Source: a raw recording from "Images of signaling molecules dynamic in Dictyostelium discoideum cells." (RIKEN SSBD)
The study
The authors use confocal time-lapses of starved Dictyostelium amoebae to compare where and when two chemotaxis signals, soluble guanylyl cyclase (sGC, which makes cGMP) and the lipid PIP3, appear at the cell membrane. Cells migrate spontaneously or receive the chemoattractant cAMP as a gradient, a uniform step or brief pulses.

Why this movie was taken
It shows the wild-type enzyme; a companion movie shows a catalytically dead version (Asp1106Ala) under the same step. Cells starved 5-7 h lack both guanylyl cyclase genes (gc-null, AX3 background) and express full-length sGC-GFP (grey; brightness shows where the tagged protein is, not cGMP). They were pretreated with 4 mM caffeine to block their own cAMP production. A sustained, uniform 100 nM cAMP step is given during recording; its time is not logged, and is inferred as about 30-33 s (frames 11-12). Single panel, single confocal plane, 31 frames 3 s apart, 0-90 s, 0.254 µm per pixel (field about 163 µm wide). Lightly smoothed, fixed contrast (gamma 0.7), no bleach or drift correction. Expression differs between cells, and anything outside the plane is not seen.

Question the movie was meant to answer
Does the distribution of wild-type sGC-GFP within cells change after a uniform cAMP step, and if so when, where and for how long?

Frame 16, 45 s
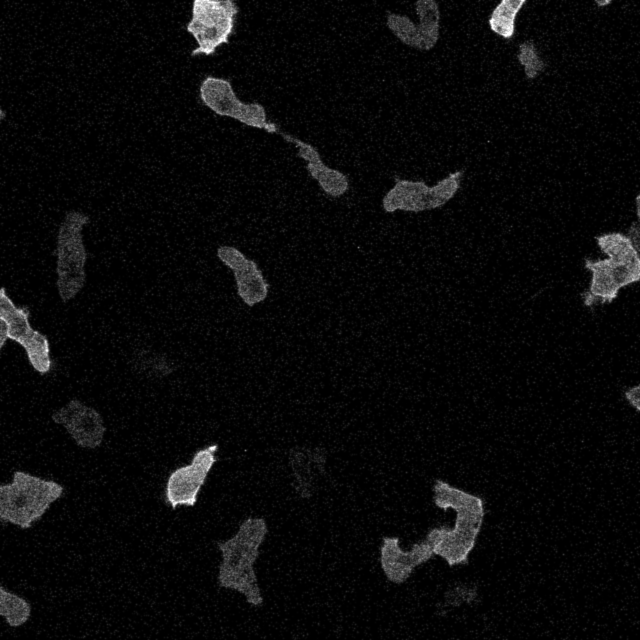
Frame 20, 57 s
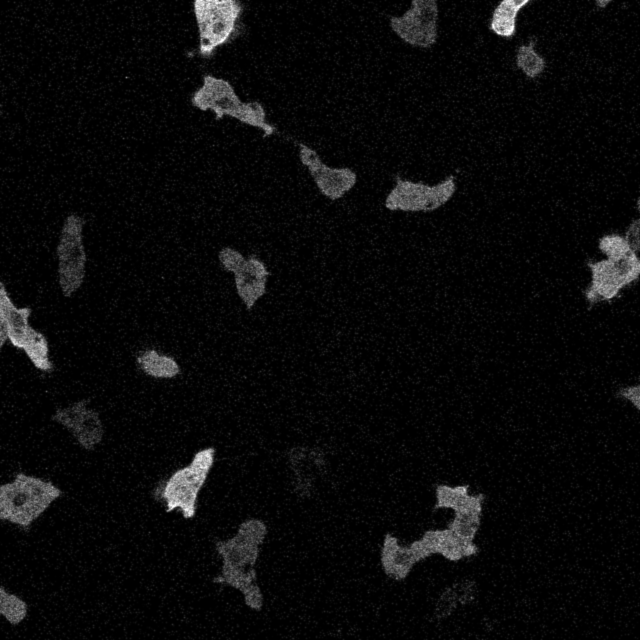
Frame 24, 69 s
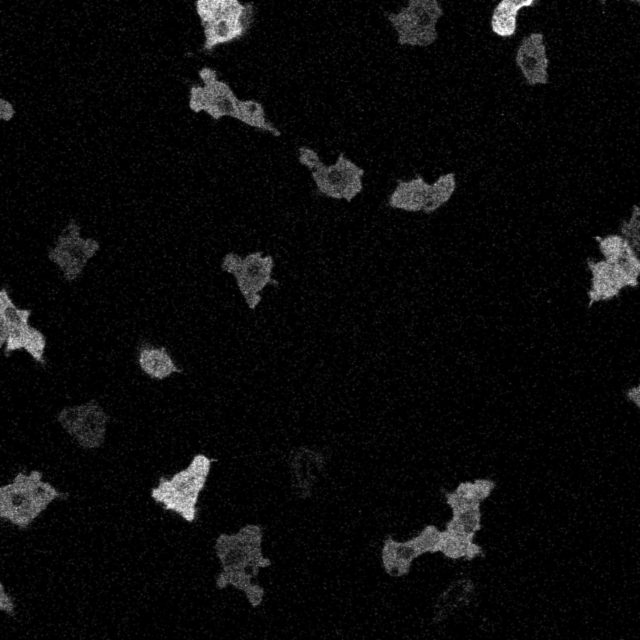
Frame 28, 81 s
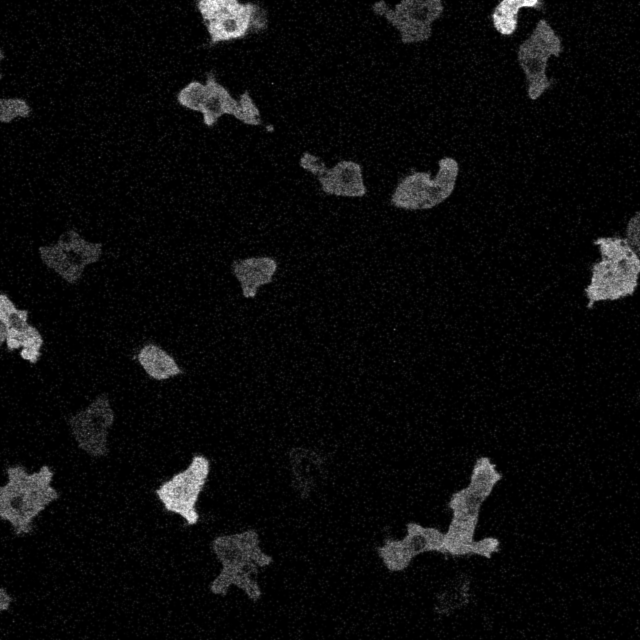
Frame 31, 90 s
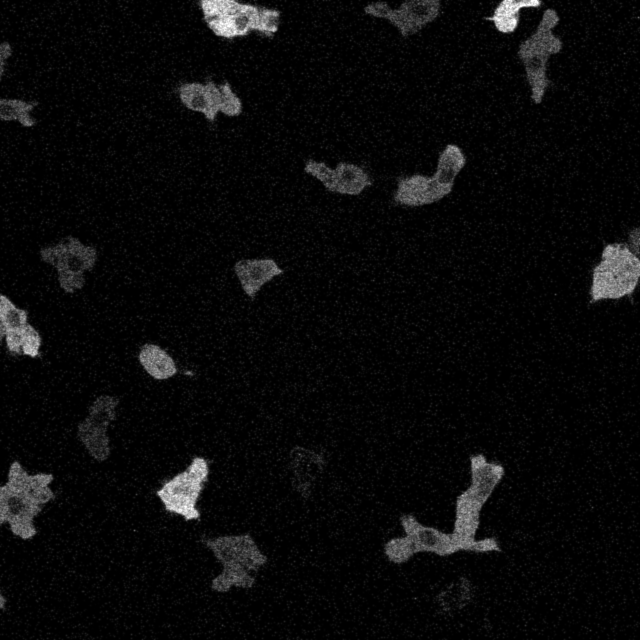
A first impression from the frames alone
Vigorous protrusion resumes without a matching sGC rim. Seen: cells become lobed or star-shaped at about 60-81 s while sGC stays mainly cytosolic, with only weak or brief tip enrichment. Before the step, the same bright cell showed strong, long patches on remodelling cortex. Inference: the cortex may stay refractory to sGC binding, or later protrusions may use an actin structure that holds sGC poorly. Either would separate actin-driven protrusion from sGC docking in time.

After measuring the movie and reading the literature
After cAMP, lobes return with less edge contrast
After a uniform attractant dose briefly drew a signalling enzyme to the whole edge of these amoebae, the cells began protruding again, somewhat slower than before, and in 10 of 13 tracked cells less of the edge stood out as enzyme-bright against the cell interior, partly because the interior got brighter, while growing tips themselves showed no reliable drop.

No test available here identifies the mechanism: that needs actin or PIP3 imaging and a second cAMP pulse. The one tip-level test I could run did not support uncoupling.

Before the uniform cAMP step, patches brighter than 1.3 times cytosol covered about 10% of the cell outline. The step drew sGC to the whole edge by frames 13-14, and it was gone by frame 17, when edge advance also paused. Protrusion then returned, though per cell it was somewhat slower than before (lower in 10 of 13, p=0.04). Relative edge patches did not: they covered about 1%, lower in 10 of 13 cells at this cut-off and in 9 and 11 of 13 at two others, and in 9 of 13 at the end of the movie. Of the five cells the first reader named, three fit and two did the opposite; the central cell shows bright tips.

The claim that later protrusions leave sGC behind is not shown. Fast edges have the same enrichment before and after. New protrusions carry a median of 1.22 before and 1.20 after, lower in 7 of 11 cells, with an interval of -0.24 to +0.11. Before the step the advancing edge was richer than static cortex in only 5 of 13 cells, and in 9 of 13 after, so this measure shows no coupling that could have been lost.

Part of the contrast change comes from the denominator. Cytosol brightens in 9 of 13 cells, and absolute rim brightness does not fall. Release from the cortex would brighten cytosol, but so could a thicker section or a focal shift; this single, smoothed plane with display gamma cannot separate them, although the rim-minus-cytosol difference also falls in 9 of 13. Gamma was inverted before measuring. Projection and time averaging are not issues for single-plane frames, and bleaching is not. Excerpting matters: the movie ends at 90 s, so any later recovery of patches is unseen.

In the dead-enzyme movie the relative rim persists in 16 of 17 cells, suggesting enzyme activity is needed for release. Those cells protrude less and their cytosol dims, so it is not a clean control for this point.

The nearest work opened, a review (PMC10933043), describes sGC as excitable, with cGMP feedback, a 10-20 s refractory period and pseudopods carrying sGC, PIP3 or both. What is left is duration: relative patches scarce for about 45 s after the rim fades. Ordinary adaptation to a constant stimulus would explain that. This describes 13 cell tracks in one movie; the source paper could not be read.

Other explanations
1) Cell shape, focal plane or cytosol brightness (about 35%, raised after): cells change from elongated to lobed, mean in-plane brightness rises in 9 of 13 and cytosol in 9 of 13, so a ratio falls with no change in docked enzyme. Against as sole cause: rim-minus-cytosol difference also falls (9 of 13), and outside-edge profile is nearly unchanged, 0.24 to 0.28. A single plane cannot separate release from thickening.
2) Later protrusions use an actin structure that binds sGC poorly (about 10%): predicts lower sGC at matched fast edges and tips; not found (4/12 and 8/12 lower; 7/11 lower), wide intervals, no actin channel.
3) Cell mixture or chance as sole cause (about 5%): 13 tracks, some merging or splitting (5, 16, 19), some at field edges, dim ones noisy; single clean cells too few to test (3 of 4).
4) Bleaching or saturation: rejected, field mean 9.97 to 10.18.

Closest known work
Nearest opened: PMC10933043 (passages). Same: sGC at the leading edge, whole-membrane response to uniform cAMP, 10-20 s refractory period, cGMP negative feedback, pseudopods carrying sGC, PIP3 or both. Differs: a review, with no per-cell comparison of relative edge patches and edge speed before and after a sustained step in the passages read. What is left as new is only that relative edge patches stay scarce to the end of the movie, about 45 s after the rim fades, in 9 of 13 cells (frames 27-31). PMC545927, Veltman et al. 2005: tried, not in the open collection, known only from the review's citation. PMC7465517 (opened): cyclase activated in the extending pseudopod; no step response of sGC position. PMC3795335: opened, search words gave no match.

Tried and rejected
Slope of rim on edge speed: near zero before (0.004) and after (0.013), and similar using the next 3 s, so it cannot show uncoupling. Advancing minus static rim: positive in 5 of 13 cells before and 9 of 13 after, the opposite of the uncoupling idea. My earlier wording "as fast as before" was withdrawn: paired gain is lower in 10 of 13. Absolute patch count above pre-step cytosol: fails its positive control (rim higher in only 4 of 13), so it decides nothing. Ratio measures pass their control at frames 13-15. Bleaching and saturation rejected. The first segmentation script printed nothing and did not finish the dead movie; rerun with small objects skipped.

